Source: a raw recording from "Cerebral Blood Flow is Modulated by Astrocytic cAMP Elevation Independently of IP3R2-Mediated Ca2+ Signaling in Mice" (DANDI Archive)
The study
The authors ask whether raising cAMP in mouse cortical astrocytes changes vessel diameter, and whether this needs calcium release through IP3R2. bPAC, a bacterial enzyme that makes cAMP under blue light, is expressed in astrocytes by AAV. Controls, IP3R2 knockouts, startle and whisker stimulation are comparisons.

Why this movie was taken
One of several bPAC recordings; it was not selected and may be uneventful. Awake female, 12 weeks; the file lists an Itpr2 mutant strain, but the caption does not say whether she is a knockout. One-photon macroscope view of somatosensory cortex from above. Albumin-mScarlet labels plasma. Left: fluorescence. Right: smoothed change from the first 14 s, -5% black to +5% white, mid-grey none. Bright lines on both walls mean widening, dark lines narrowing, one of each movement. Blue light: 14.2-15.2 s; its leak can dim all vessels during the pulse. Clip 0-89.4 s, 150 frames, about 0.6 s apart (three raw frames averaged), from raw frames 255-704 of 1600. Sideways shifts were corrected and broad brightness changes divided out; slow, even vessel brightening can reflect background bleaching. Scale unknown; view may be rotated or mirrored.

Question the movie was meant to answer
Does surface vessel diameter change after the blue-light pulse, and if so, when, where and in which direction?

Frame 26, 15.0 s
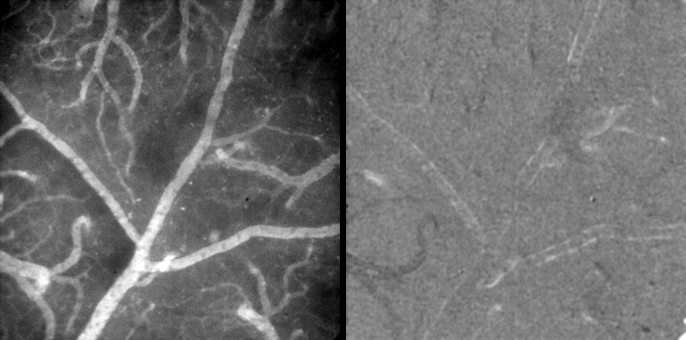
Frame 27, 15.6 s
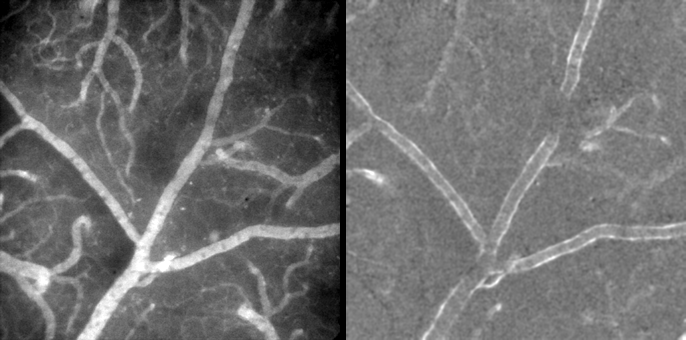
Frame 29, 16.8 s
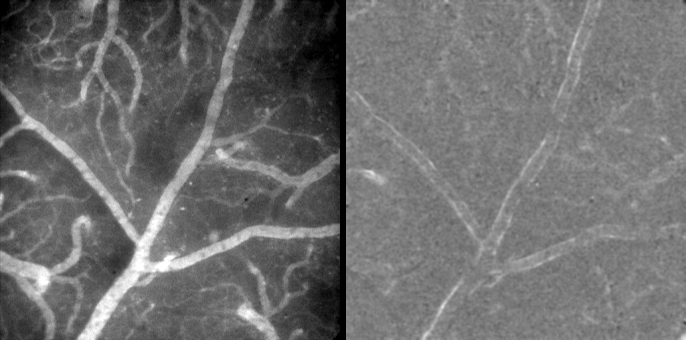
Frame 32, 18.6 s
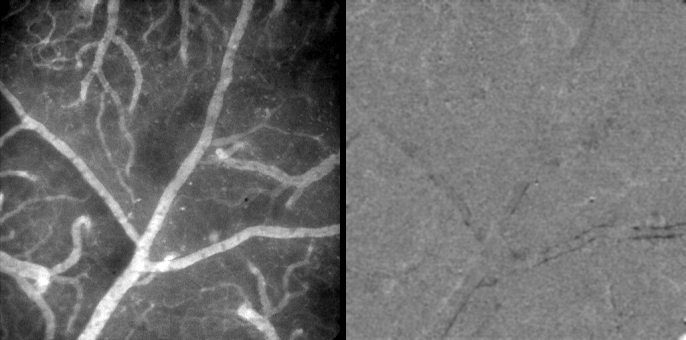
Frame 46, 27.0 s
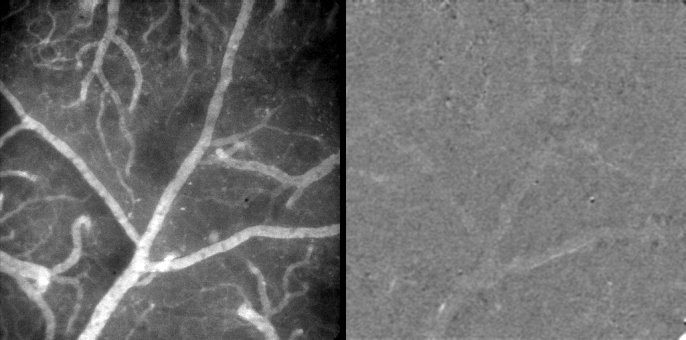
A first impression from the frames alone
Constriction below resting calibre after the light-associated dilation, missing after the later dilation. Seen: paired dark wall lines appear from 18.6 s, are strongest at about 20.4 s (about 7% narrow by the earlier measurements), are still present at 22.8 s and have gone by about 25 s. This is the only narrowing clearly beyond the spontaneous troughs. After the longer dilation at 74-80 s the trunks show only an ordinary trough. If the undershoot were simple muscle rebound, the longer dilation should produce at least as much. Inference: the light may have recruited a constrictor component, such as sympathetic arousal, astrocyte-derived constrictor or a delayed cAMP effect, that the later dilation lacked. There is one example of each.

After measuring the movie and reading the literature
Brain arteries narrow after a brief light-timed widening
In one recording, after a one-second blue flash the surface arteries of an awake mouse widened for about three seconds and then narrowed below their resting width for about five seconds, whereas no such narrowing followed a longer, unprompted widening a minute later.

First, what could not be tested: there is one light pulse in this film, the only control film shows no light response, and behaviour was not recorded. The cause is therefore open.

The narrowing is real. Six of six stretches of the arterial tree widened together just after the blue pulse, by 11% on average at 15.6 s, then fell through resting width at about 18.5 s to -6.7% at 20.4 s and recovered by about 25 s. The side branch narrowed most (about -9%), the lower trunk least (-3.9%). Both walls moved inward and seven neighbouring vessel segments did not narrow, which argues against sideways motion, focus and bleaching. The right panel's wall signal agrees. In five of six stretches no other 6-s window is nearly as low; in the left branch one is equal. Frame averaging could not create a width below baseline, but the excerpt leaves only one pulse to judge.

The contrast with 74-80 s is also real. That dilation had three times the area, yet width then dropped only about to its level just before. Carrying the light undershoot over in proportion predicts -13 to -16%; at most -3% was seen. A simple linear rebound does not fit, as the first reader argued.

A constrictor recruited by light is not shown. A light-free short dilation at 64 s was followed by a trough of about 0.7 of its height, against 0.6 after light. Texture change outside the arteries is raised at 73, 77 and 80 s; I infer repeated movement, and continuing drive could hide an undershoot.

Other films cut both ways. An undershoot followed two of three light-timed dilations, both in one mouse; the third, in another bPAC mouse whose widening began at or before the light, had almost none. It followed one of six light-free dilations. That leans towards a trigger effect and against my reading, but the numbers are too small to decide.

Dilation then constriction is established for brief sensory stimulation in mice, awake ones included, with NPY and type-I nNOS neurons implicated. The same group found that a blue LED dilates arterioles in opsin-free awake mice and suggested startle. The source paper could not be found; only its record was read.

My reading: an ordinary undershoot after a brief arousing flash, about 0.6 likely. Left as new is one comparison within one film: the longer dilation lacked it. Many dilations sorted by trigger, length and movement, in bPAC and control mice, would decide.

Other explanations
1. A constrictor recruited by light through astrocyte cAMP. For: the deepest trough of this film follows light; an undershoot followed 2 of 3 light-timed dilations. Against: both are from one mouse, the other bPAC mouse had only -1.1% after +7.0%, and a light-free dilation at 64 s undershot too. Decisive test (bPAC against opsin-free mice with equal dilations) not possible here. About 0.08.
2. Arousal-linked noradrenergic or sympathetic constriction, stronger after startle than after self-generated movement. Fits the data, including the lower count after light-free dilations; nothing here measures it. About 0.17.
3. Chance coincidence with a vasomotion trough. For: n = 1 pulse, and the left branch has a 6-s trough as deep elsewhere. Against: in 5 of 6 stretches and the mean, the light trough is clearly the deepest of the film. About 0.1.
4. Artefact (leak, focus, bleaching, sideways motion). Against: both walls move inward in 6 of 6, seven neighbouring segments do not narrow, shift at most 0.13 px, trough 5 s after the pulse. About 0.02.
5. Direct photodilation of vessel muscle (PMC5290324) with rebound. Could explain the dilation; the control film shows none here. Undershoot not found in the passages read. About 0.03.

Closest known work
Nearest opened: PMC4933561 (passages). Mouse cortical arterioles dilate then constrict after brief sensory stimulation, also awake; about half of the anaesthetised measurements constrict by more than 1%; NPY acting on Y1 receptors. Same: sequence and time scale (constriction sought 3-13 s after onset). Differs: sensory or interneuron stimulation, diving arterioles, averaged trials. Left as new: only that one longer spontaneous dilation in the same vessels lacked the undershoot.
PMC12604857 (passages): a 0.1 s whisker puff in awake mice gives a blood-volume undershoot at 2-4 s, absent after type-I nNOS neuron ablation. Differs: total haemoglobin, no astrocyte manipulation.
PMC10487464 (passages): same group and preparation; a 3 s blue LED dilates arterioles in controls (17.9%) and astrocyte-opsin mice (14.5%), difference not significant, attributed to visual startle. Differs: Gq receptor; no undershoot in the passages read.
PMC5290324 (passages): blue light dilates arterioles in naive brain; undershoot not found in the passages read.
PMC9780254 (passages): astrocytes contribute to sustained but not brief evoked dilation; undershoot not found in the passages read.

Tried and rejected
Sideways or focus artefact: rejected (both walls inward, seven neighbouring segments do not narrow).
Linear rebound alone: predicts -13 to -16% after the 75-80 s event. A first unregularised version was numerically unstable and was discarded.
Undershoot exclusive to light: weakened by the 64 s event and by rec_16130354, but light-free dilations in other films mostly lacked one, so a trigger effect is not rejected.
Automatic event table: unreliable for the long event, whose pre-event window fell inside the dilation, and for the 27 s 'peak', whose window fell inside the undershoot; events at 84.6 and 86.4 s were left out of the count because the film ends too soon.
Non-artery texture as a motion proxy: contaminated during and just after the pulse.
Source-paper text: not found. One final search was refused, no searches left.

